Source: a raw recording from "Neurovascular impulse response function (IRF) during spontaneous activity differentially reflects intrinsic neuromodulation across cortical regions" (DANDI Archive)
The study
The authors use widefield imaging of dorsal cortex in awake, head-fixed mice to ask whether the coupling between spontaneous neuronal activity and haemodynamics depends on neuromodulation.

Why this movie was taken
It is one of many resting-state recordings, with no stimulus, and was not picked for what it shows. Female Thy1-jRGECO1a mouse with a GRAB-NE sensor; cranial windows over both hemispheres, anterior up. Left: jRGECO1a, population neuronal calcium. Middle: GRAB-NE, norepinephrine. Right: total haemoglobin (blood volume) from reflectance. Same field in each; brighter is more, relative to each pixel's clip median; black is outside the exposed cortex. Single cells are not resolved. Excerpt of 54 s from 6000 frames at 10 Hz; calcium uses every 3rd frame, the others every 6th with one interpolated between. Fluorescence was corrected for haemoglobin absorption, but vessel artefacts can remain; motion and bleaching were not corrected for this clip. Spatial scale not recorded. Separately logged: pupil about 31-38% of eye diameter until 40 s, peaking near 53% at 46-48 s; body movement is highest at about 40-48 s.

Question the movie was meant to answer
How do calcium, norepinephrine and blood volume vary over the cortex at rest, and how do they relate to each other and to arousal?

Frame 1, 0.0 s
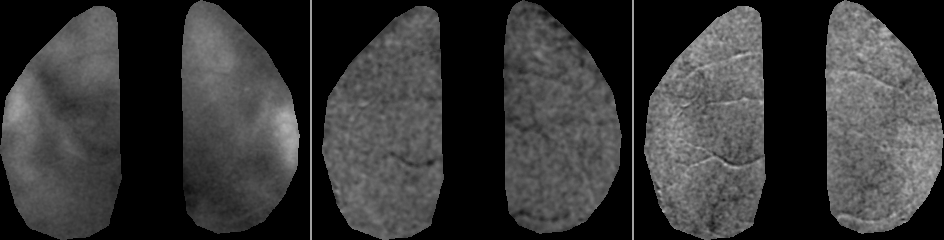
The dorsal cortex of an awake mouse is being followed through three linked processes. Thy1-driven jRGECO1a in excitatory, mainly pyramidal, neurons reports summed population calcium, including activity in superficial dendrites and axons. GRAB-NE reports extracellular norepinephrine, released by widely branching axons of the locus coeruleus, a brainstem nucleus that fires more with arousal. Total haemoglobin reports blood volume, set by arteriole tone: in other work, local activity dilates arterioles within about a second or two, whereas norepinephrine can constrict them. The recording can therefore show whether blood volume follows local neurons, a brain-wide arousal signal, or both.

At the start, the mouse is awake but quiet, with a small logged pupil. Neuronal activity is already spatially structured: calcium is highest in lateral patches of both hemispheres, probably lateral somatosensory cortex, and lower in posterior medial cortex on one side. The rough mirror symmetry fits spontaneous activity coordinated through the corpus callosum or shared thalamic input. Norepinephrine is low and nearly even, without a matching lateral hotspot; the close-up's fine mottling is probably noise. Blood volume is moderate, and slightly higher laterally, which may reflect recent activity there, but one frame cannot establish the lag. The sharp lines follow surface vessels and may include motion or correction residue.

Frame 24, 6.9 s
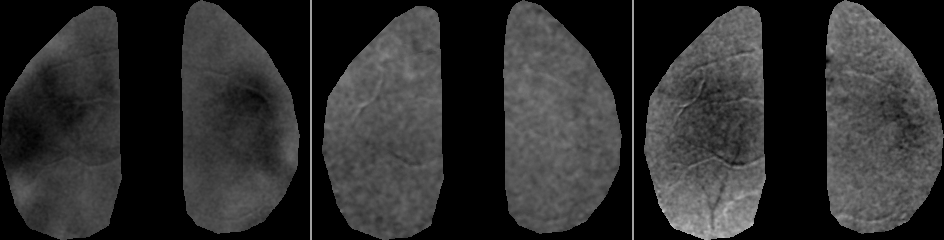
Cortical activity is turning over within seconds while the mouse stays quiet. The lateral calcium patches give way to a brief, nearly cortex-wide burst at 0.3 s, strongest in left posterior, probably visual, cortex. Activity then appears in right frontolateral cortex at 3.6 s, and at 4.8-5.1 s left posterior neurons fire again with only a weak counterpart on the right. By 6.9 s both hemispheres show low calcium in lateral-to-central, probably somatosensory, cortex; populations there have probably entered a shared quiet phase, so symmetry is intermittent.

Blood volume follows the second posterior burst. Left posterior cortex starts filling by 5.4 s and peaks at 6.0 s, about a second after its neurons fired, with a curved surface vessel standing out; this fits local arteriole dilation. Central left and right lateral cortex instead lose blood from about 4.2 s. The left deficit starts before the calcium trough, so that trough cannot be its cause; earlier inactivity or vasomotion could be.

Norepinephrine signal swings by 1-2% between samples but stays nearly uniform. A control sensor that cannot bind norepinephrine flickers comparably, so with the pupil small these swings are not evidence of release. Vessel lines flip contrast on a regular cycle of about 2 s, probably slight breathing motion under-sampled by the camera.

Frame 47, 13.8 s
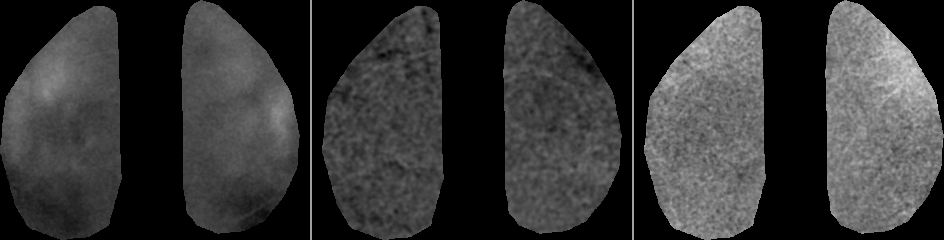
Neuronal activity rebounds from the shared quiet phase and moves across cortex, with blood volume apparently following. The quiet phase is deepest at 7.2 s. Right lateral, probably somatosensory, neurons become active first, at 7.5 s, and both sides fire together at 9.0-9.3 s, most strongly on the left. Left frontal and anterolateral foci follow at 10.2-11.4 s, and medial central cortex becomes active on both sides at 12.3-12.6 s, as lateral cortex quiets. This sequence could be a travelling wave or successive recruitment of connected areas.

Blood volume rises broadly and peaks in frontal and lateral cortex at about 10.2 s, roughly a second after the lateral calcium peak. The left central deficit persists through 12.6 s and refills by 13.2 s, under a second after medial neurons became active. Both delays fit neurovascular dilation, but the fill extends beyond the active patches, so local calcium alone is a poor predictor.

Norepinephrine signal dips near 8.4 and 11.4 s and partly recovers in between, without a sustained trend. It stays low frontally at 12.6 s, where blood volume is high, so reduced noradrenergic constriction could contribute, but dips of this size are close to sensor noise.

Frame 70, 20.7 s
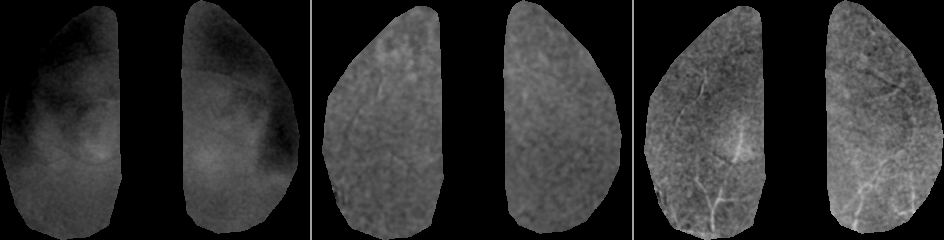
Neurovascular coupling shows clearly at one site. After brief left central bursts at 15.3-15.9 s, medial central cortex fires strongly at 17.7-18.0 s, calcium rising about 9% on the left and 5% on the right; this is probably trunk/hindlimb somatosensory or adjoining parietal cortex. A slight rise in logged body movement at 16-18 s makes a small limb or trunk movement a plausible trigger. The left blood-volume focus emerges between 18.0 and 18.6 s, stands out most at about 19.2 s after calcium has fallen, then shrinks toward surface vessels by 20.7 s. The roughly one-second lag and weaker right response fit local arteriole dilation driven by active neurons.

Around this focus, the cortex changes differently. Norepinephrine signal jumps broadly between 18.0 and 18.6 s and then holds, while frontal and lateral blood volume falls steeply from 18.0 to 20.4 s. Frontal and lateral calcium is not low until about 19.5 s, so lost neuronal drive cannot have started this emptying, though it could deepen it. Noradrenergic constriction is the better candidate, but the pupil stays small, so any locus coeruleus activation is probably modest. The left blood-volume focus leaves no matching norepinephrine dip, which weighs against residual absorption there.

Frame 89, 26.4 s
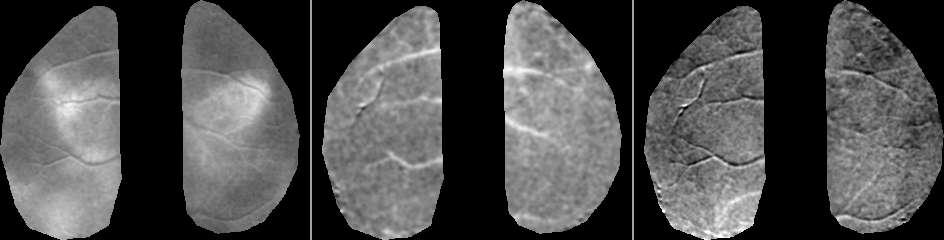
Neuronal populations recover from the quiet phase one region at a time, blood volume follows in several, and at the end arousal signalling appears to rise. Left lateral cortex fires at 22.8 s, right central-lateral, probably somatosensory, cortex at 23.1-23.7 s; right anterolateral blood volume is raised by 24.6 s. Left medial and posterior, probably visual, populations are active at 24.6-24.9 s. Left posterior cortex fills by 25.2 s and peaks at 25.8 s, where a curved surface vessel stands out; medial cortex fills by 25.8 s. These repeats at new sites strengthen the case for locally driven arteriole dilation.

A broader component adds to this. Blood volume is high at 21.6 s, low at 23.4 s and high at 25.2-25.8 s, while the norepinephrine signal does the opposite. A norepinephrine-insensitive sensor in another mouse shows no such broad opposition, which makes residual haemoglobin absorption a less likely cause.

At 26.4 s central-to-anterolateral cortex fires on both sides, the most widespread burst since the first second, as logged movement rises slightly. Between 25.8 and 26.4 s norepinephrine signal jumps by about 2.5% everywhere and blood volume drops. This fits a brief arousal with noradrenergic constriction; bright vessel lines show that motion or vessel absorption adds to it.

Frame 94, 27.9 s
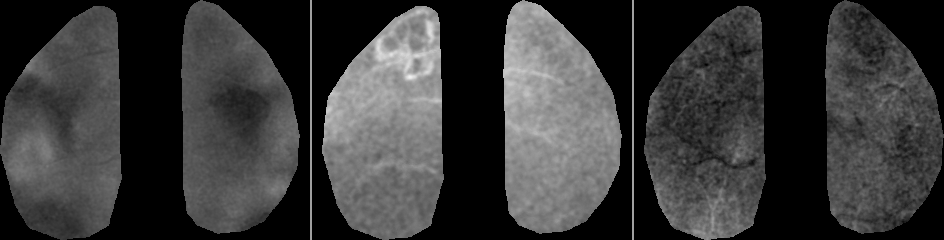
Cortical populations pass abruptly from shared activity into another quiet phase, while norepinephrine remains raised. Central-to-anterolateral calcium fades on both sides from 26.4 to 27.3 s. On the right, a deep trough along lateral cortex at 27.6 s lies more centrally by 27.9 s as the lateral rim recovers, while left posterolateral neurons become active. The quiet state therefore travels or is recruited region by region, as activity was.

Norepinephrine signal is the highest so far and broad, staying 1.0-1.7% above its usual level from 26.4 s, longer than the sensor's sample-to-sample flicker. The logged pupil is slightly larger at 26-28 s than in the preceding bins, so a modest arousal is plausible.

Blood volume falls across the field throughout. Left medial cortex, filled earlier, only loses blood less than its surroundings, and left anterolateral cortex, equally active at 26.4 s, is as depleted as frontal cortex by 27.9 s. A strong burst without filling, under raised norepinephrine, fits constriction opposing local dilation, although one episode cannot show this. The sharp polygonal rings in left frontal cortex are probably optical or motion-related, since diffuse release should not form such outlines.

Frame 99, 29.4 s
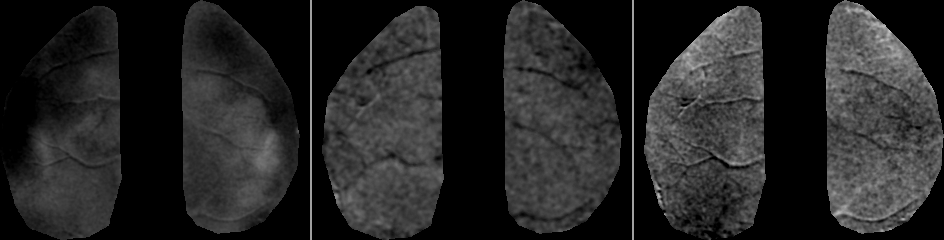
Neuronal populations on the two sides fall into step, then separate. As left lateral cortex peaks at 28.2 s, small anterolateral foci, probably face-related sensorimotor cortex, become active on the left and then on both sides by 28.5 s, which fits callosal or shared thalamic drive. Lateral neurons then fall quiet on both sides by 28.8 s. By 29.4 s the right posterolateral group has rebounded while the left stays deeply quiet.

Blood volume reaches its lowest mean level at 28.2 s and then rises, most frontally and laterally, extending well beyond the active patches. Left posterior cortex instead keeps emptying through 29.4 s. It was already losing blood before its calcium trough at 28.2-28.5 s, so that trough cannot have started the loss but could prolong it.

Norepinephrine signal peaks at 28.2 s, the highest so far, then falls sharply and broadly to below its usual level by 29.4 s. Blood volume begins to recover as this fall begins, so relief of noradrenergic constriction could contribute. Left posterior cortex has little of the norepinephrine excess at 28.2 s but falls with the rest, so local differences are too small to decide between constriction and residual absorption.

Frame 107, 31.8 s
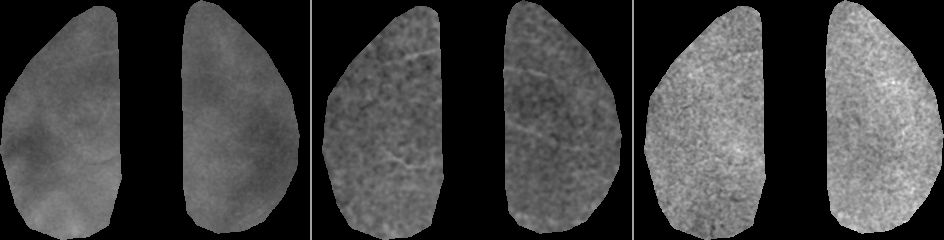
Cortical neurons swing out of a widespread quiet phase, which deepens at 29.7 s, into activity that moves among regions. By 30.3 s right lateral and anterolateral populations, probably somatosensory, are strongly active, with a weaker left counterpart. By 30.9 s they are quiet and medial central cortex is modestly active on both sides, more on the right. By 31.5 s posterior, probably visual, cortex is active on both sides, while lateral troughs persist.

Blood volume rises broadly from 29.4 to 31.2 s. Right anterolateral filling at 31.2-31.8 s follows local calcium by about a second, fitting arteriole dilation. The left medial blood focus already shows at 30.6 s, before the medial calcium burst, and the stronger right burst leaves no comparable focus, so local calcium is again an incomplete predictor.

Norepinephrine signal rises with blood volume until 30.6 s, falls by 31.2 s, and is back near its usual level at 31.8 s while blood volume stays high. Neither constriction nor residual absorption alone predicts rising together. The changes are about 1%, within the flicker of an insensitive sensor, so they say little about release.

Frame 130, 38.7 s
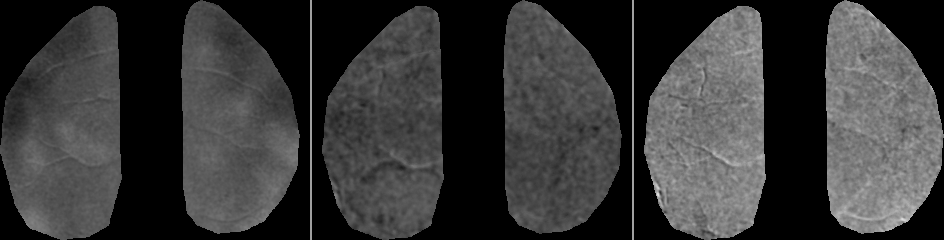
Cortical neurons alternate between lateral and medial activity, and blood volume follows in some regions. Lateral, probably somatosensory, populations fire on both sides at 32.7-33.6 s, extending to right central-to-anterolateral cortex at 33.0 s. Medial frontal neurons are active at 33.9-34.2 s as lateral cortex quiets, and nearly the whole cortex is silent at 34.5 s. Medial and posterior cortex is active on both sides by 35.4 s and again at 37.5-37.8 s, separated by a left-dominated lateral burst at 36.6-36.9 s.

Frontal blood volume is high from 35.4 s, one to two seconds after frontal activity. Left posterior cortex is still depleted at 35.4 s and refills over 36.0-36.6 s, about a second after its neurons fired. Both fit delayed arteriole responses, but right central cortex does not fill at 34.2 s despite its burst.

Norepinephrine signal is high at 33.0 s and 37.8 s, when blood volume is low, and low at 36.0 s and 38.7 s, when it is higher. A norepinephrine-insensitive sensor does not mirror blood volume broadly, so slight noradrenergic constriction remains a fair reading. The frontal-posterior mirror at 35.4 s and vessels that reverse sign leave room for local absorption and motion.

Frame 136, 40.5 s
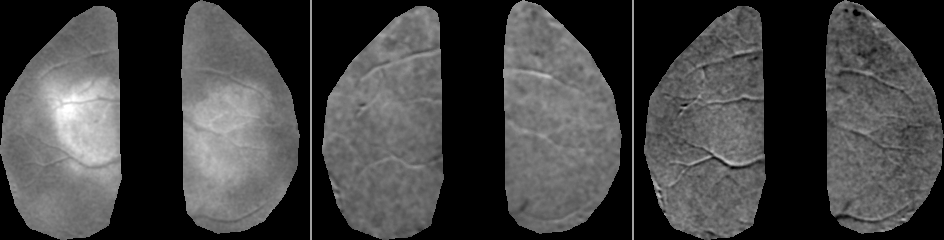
Cortical neurons leave a brief, widespread quiet phase at 39.0 s and build a strong focal burst, as the mouse begins to move. Medial central populations become active on both sides by 39.3 s and strengthen to 39.9 s. On the left, activity gathers along their lateral edge at 40.2 s, then fills and extends in front of the patch by 40.5 s; the right rises less. This is the area that burst at about 18 s, probably limb and trunk sensorimotor cortex, driven by motor commands, sensory feedback or both. The patch crosses vessels and is bilateral, so motion alone cannot explain it.

Norepinephrine rises broadly from 39.0 to 39.6 s, by about 1.7%, and stays raised, as expected if locus coeruleus neurons begin firing with arousal. Blood volume falls to 39.6 s, most clearly right laterally, but rebounds at 40.2 s, when medial and left posterior cortex fill, about a second after the first medial activity. By 40.5 s it is falling again. Norepinephrine and blood volume therefore oppose each other at first, but constriction is not yet sustained. Vessel contrast keeps flipping on its usual cycle, so it is not by itself a sign of the new movement.

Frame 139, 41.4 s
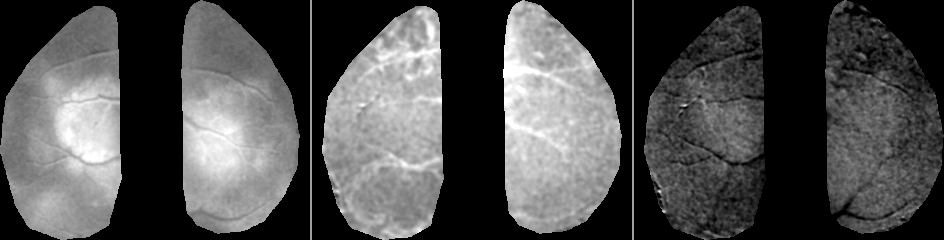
The arousal system now appears to engage along with movement, and blood volume splits into a broad loss with local sparing. Medial central, probably limb and trunk sensorimotor, neurons intensify to a peak on both sides at 41.1 s, calcium rising about 12% on the left and 10% on the right, and stay active at 41.4 s. Activity rises over the whole cortex as well: even frontal calcium is 2-3% above its usual level, higher than in nearly all of the quiet period.

Norepinephrine triples between 40.8 and 41.4 s, reaching about 3%, most on the right and in medial frontal cortex and least in left posterior cortex. Widespread locus coeruleus release fits this, and the logged pupil dilation comes later. Left posterior cortex is low in both norepinephrine and blood volume, so residual absorption alone cannot explain the pattern, though vessel-bound signal remains suspect.

Blood volume drops broadly by about 1 uM by 40.8 s and stays low, most of all frontally. Since frontal neurons are more active than before, lost neuronal drive cannot explain that loss; constriction can. The drop starts before the steepest norepinephrine rise, so its first part may have another cause. The left medial focus is relatively spared by 41.4 s, about a second after its neurons became active, so local dilation probably opposes a wider constriction.

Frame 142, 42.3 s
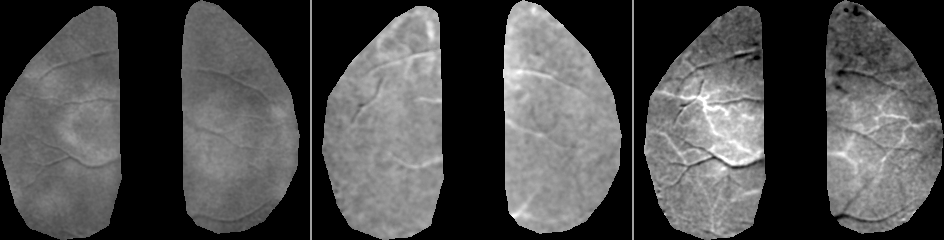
Arterioles feeding the active sensorimotor cortex dilate as its neurons fall quiet. Left medial activity stays intense and spreads anterolaterally at 41.7 s, then collapses on both sides by 42.3 s. Its left centre fades first, leaving a rim of activity; rim neurons may have been recruited later, but fresh blood absorbing light at the centre could exaggerate this.

A branching surface tree, probably pial arterioles, stands out over the left patch by 42.0 s and strengthens along with the tissue it supplies. This is about one and a half seconds after the burst strengthened. Left medial blood volume gains some 2 uM from 41.4 to 42.3 s. A weaker tree appears on the right, gaining about 60% as much although its calcium was nearly as strong. Filling also reaches branches beyond the patch, perhaps by dilation conducted upstream along vessel walls. Frontal cortex recovers only partly and remains depleted.

Norepinephrine signal falls slightly by 42.0 s and more by 42.3 s, so relief of constriction could assist, but it is still far above its resting level while the local filling proceeds. The strong left blood focus leaves no matching norepinephrine dip at 42.0 s, arguing against simple residual absorption there, though some vessel lines remain suspect.

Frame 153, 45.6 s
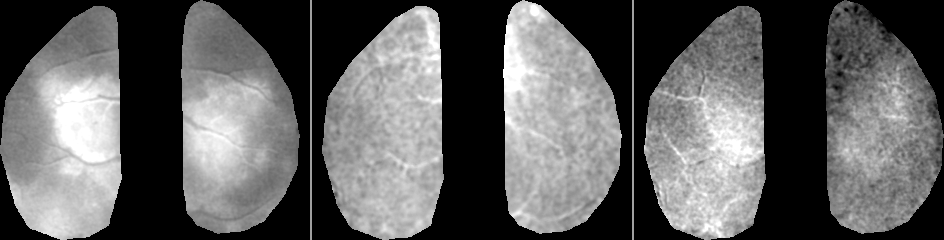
Limb and trunk sensorimotor neurons, probably engaged by ongoing movement, fire in repeated bursts. The quiet at 42.3 s was a pause, not the end of their activity. Both medial central patches reactivate by 42.6 s, peak at 43.5 s, weaken through 44.4-45.0 s, then surge again at 45.6 s and extend anterolaterally on the left. The left patch keeps nearly the same sharp lateral border, suggesting recruitment within a fixed functional area. Left posterior, probably visual, neurons burst at 43.5 s and again, more strongly, at 45.0 s.

Blood volume stays raised medially through the calcium dips, so the slow vessels appear to smooth successive bursts. The arterial tree gives way to diffuse filling, probably as capillaries and small vessels fill. Left posterior cortex is depleted at 43.8 s, begins refilling by 44.4 s, about a second after its first burst, and is full by 45.6 s.

Norepinephrine rises broadly from 42.6 s, reaching over 3% by 45.0 s and more in medial frontal cortex, as the pupil approaches its logged peak, fitting locus coeruleus release. Frontal calcium stays 1-3% above its usual level, yet frontal blood volume stays low, which fits constriction outweighing local drive. In locomoting mice, blood volume likewise rises in limb somatosensory cortex but is unchanged or slightly reduced frontally (PMC6893036).

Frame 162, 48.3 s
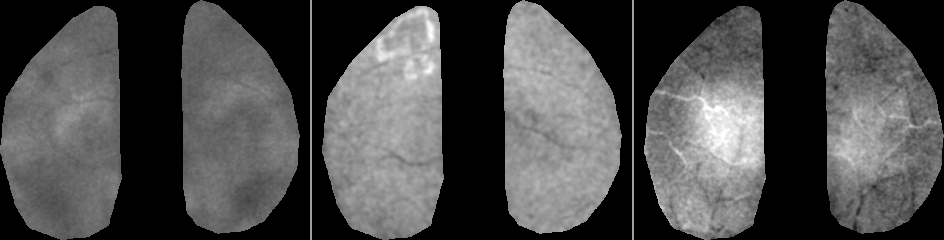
The sensorimotor bout peaks and then ends: limb and trunk neurons fall quiet as logged movement subsides, while their blood supply outlasts them. The left medial population peaks at about 45.9 s, with a smaller right anterolateral focus. Its centre fades first, leaving an active lateral and posterior rim until 48.0 s, and by 48.3 s calcium is low across both hemispheres. Absorption by the blood-filled centre could exaggerate the rim, but calcium also falls where the rim was, so the shutdown is probably neuronal.

Blood volume over the left patch is highest around 46.2-47.4 s and remains focal at 48.3 s, as expected if dilated vessels relax more slowly than neurons. Left posterior, probably visual, cortex burst at 45.9 s and stays filled through 47.4 s, then drains.

Norepinephrine reaches its highest level so far at 46.2 s, about 4% on average and nearly 5% in medial frontal cortex, then declines unevenly to about 2% at 48.3 s. The pupil stays near its peak through 48 s; in other work pupil dilation follows locus coeruleus spikes by about 2 s (PMC7963470). Frontal blood volume recovers only slightly as norepinephrine declines, so reduced constriction does not promptly restore it. The persistent left frontal rings remain probably artefactual.

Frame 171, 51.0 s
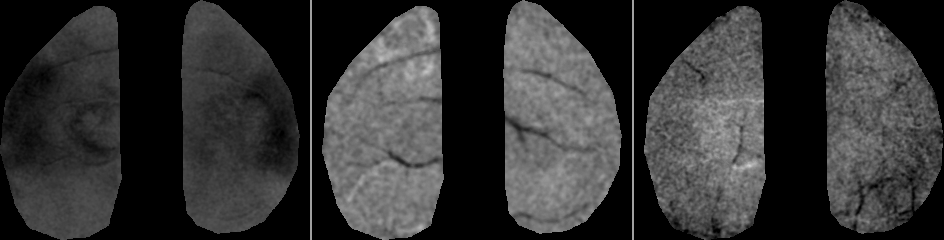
Cortex enters a deep quiet phase after the movement bout, and its blood supply drains with it. Calcium falls broadly, interrupted at 49.8 s by a brief left lateral burst with weaker right lateral and frontal activity. By 51.0 s lateral, probably somatosensory, populations are most silent on both sides, suggesting shared withdrawal of drive.

The left medial blood focus is still strong at 48.6 s, then fades with the lateral branches feeding it as blood volume falls broadly to a minimum at 49.8-50.4 s. Arterioles are probably regaining tone as neuronal demand ends. Posterior surface vessels darken at 49.8-50.4 s, perhaps draining veins, though sign-reversing edges indicate motion.

Norepinephrine signal is still falling at 49.2 s, when blood loss has begun, and rises again only by 49.8 s. That rise therefore cannot have started the emptying, but it accompanies the steepest loss and could deepen it; residual absorption remains possible. By 51.0 s norepinephrine falls and blood volume partly recovers, diffusely. The left lateral burst leaves no matching focus, so coupling remains incomplete.

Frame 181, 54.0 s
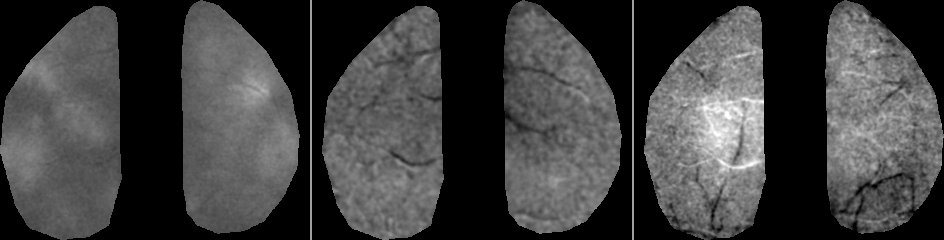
Limb and trunk sensorimotor neurons fire one more brief burst as logged movement rises again at 52-54 s, and blood again fills the left patch. Right lateral cortex leaves the quiet phase first at 51.3 s, the left follows at 51.6 s, and both lateral areas fire strongly with medial frontal cortex at 52.2 and 52.8 s. The left medial patch becomes active by 53.1 s and is strong on both sides by 53.4 s, then collapses by 54.0 s, leaving lateral and anterolateral foci. The same functional area has therefore been recruited with movement again.

Left medial tissue fills most strongly at 54.0 s, about a second after the burst appeared, fitting local arteriole dilation. The right gains less, roughly in proportion to its weaker burst. However, left medial blood volume had already risen at 52.2 s, so the burst adds to filling begun by something else, perhaps earlier activity or vasomotion.

Norepinephrine fluctuates between about 0 and 1%, well below its level during the bout, and rises together with blood volume at 52.2 s, so the broad recovery is not a simple release from constriction. The left focus leaves no clear matching norepinephrine dip. Overall, blood volume is best explained by local neuronal drive plus a broader component, probably partly noradrenergic, whose origin remains unproven here.

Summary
Excitatory neurons, blood vessels and locus coeruleus axons share this cortex but work on different scales. Neuronal populations alternate between regional bursts and widespread quiet phases lasting about a second, sometimes symmetrically, sometimes on one side. Where a region is more active than the rest of cortex, its blood volume rises about a second later, as expected if active neurons dilate local arterioles: left posterior, probably visual, cortex at 4.8-6.0 and 24.6-25.8 s, and left medial cortex at 18.0-19.2 s. Blood volume also rises and falls broadly. While the mouse is quiet, these swings oppose the norepinephrine signal and do not follow average calcium as dilation would.

A brief arousal is likely at 26.4-28.2 s: cortex-wide activity, slight movement, raised norepinephrine and falling blood volume. From 39.3 s, as stronger movement begins, medial central, probably limb and trunk sensorimotor, neurons burst on both sides. Norepinephrine rises from 39.0 s, jumps at 41.4 s and peaks near 4% at 46.2 s, while frontal cortex loses blood although its calcium is modestly raised. A branching surface tree, probably pial arterioles, stands out over the active left patch by 42.0 s, then gives way to diffuse filling that outlasts the neurons until 48.6 s. Cortex falls quiet and drains by 49.8-50.4 s; another burst at 53.4 s, again with movement, precedes further left filling at 54.0 s.

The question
The movie answers this partly. Calcium varies regionally within a second; blood volume combines local filling with broad swings; norepinephrine varies mostly broadly. Local calcium, measured against the field, best predicts local blood volume 0.9-1.2 s later (correlation about 0.4 across the cortex, 0.7 in left medial cortex), but some bursts produce no filling (26.4, 34.2 s). Before 39 s, field-wide norepinephrine and blood volume are opposed (correlation about -0.55, simultaneously or with norepinephrine leading by 0.6 s); frontally this persists through the bout. A norepinephrine-insensitive sensor in another mouse gives a weak positive relation instead, which favours noradrenergic constriction over residual absorption without excluding absorption, especially along vessels. Single quiet-period swings of about 1% are within that sensor's flicker. The arousal link rests mainly on one movement bout, with norepinephrine rising before the logged pupil. Whether norepinephrine changes the coupling itself is not shown.

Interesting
1. Left medial vessels respond more than right ones: about 0.13 against 0.08 uM per percent of local calcium, and sooner (0.9 against 1.2-1.5 s). The final burst is an exception, with responses roughly proportional to calcium. Unequal vascular reactivity or window quality could explain this. Moderate confidence; compare responses to matched left and right limb stimulation, and to inhaled carbon dioxide.

2. Frontal cortex loses about 1 uM of blood during the bout while its calcium is some 3% above its quiet level. Noradrenergic constriction may outweigh local dilation where drive is weak. Moderate confidence in the dissociation, low in its cause, because out-of-focus light could raise frontal calcium; block adrenergic receptors locally and repeat.

3. Medial bursts track movement even in the quiet period: those near 18, 26.4, 40-47 and 53.4 s all fall in two-second bins with raised body movement, whereas lateral bursts show no such relation. The patch's lateral border is nearly fixed at 40.5-45.6 s and lies slightly more medially at 18 s. This suggests one limb and trunk area recruited by small movements. Moderate confidence; record limb video and map limb responses in the same mouse.

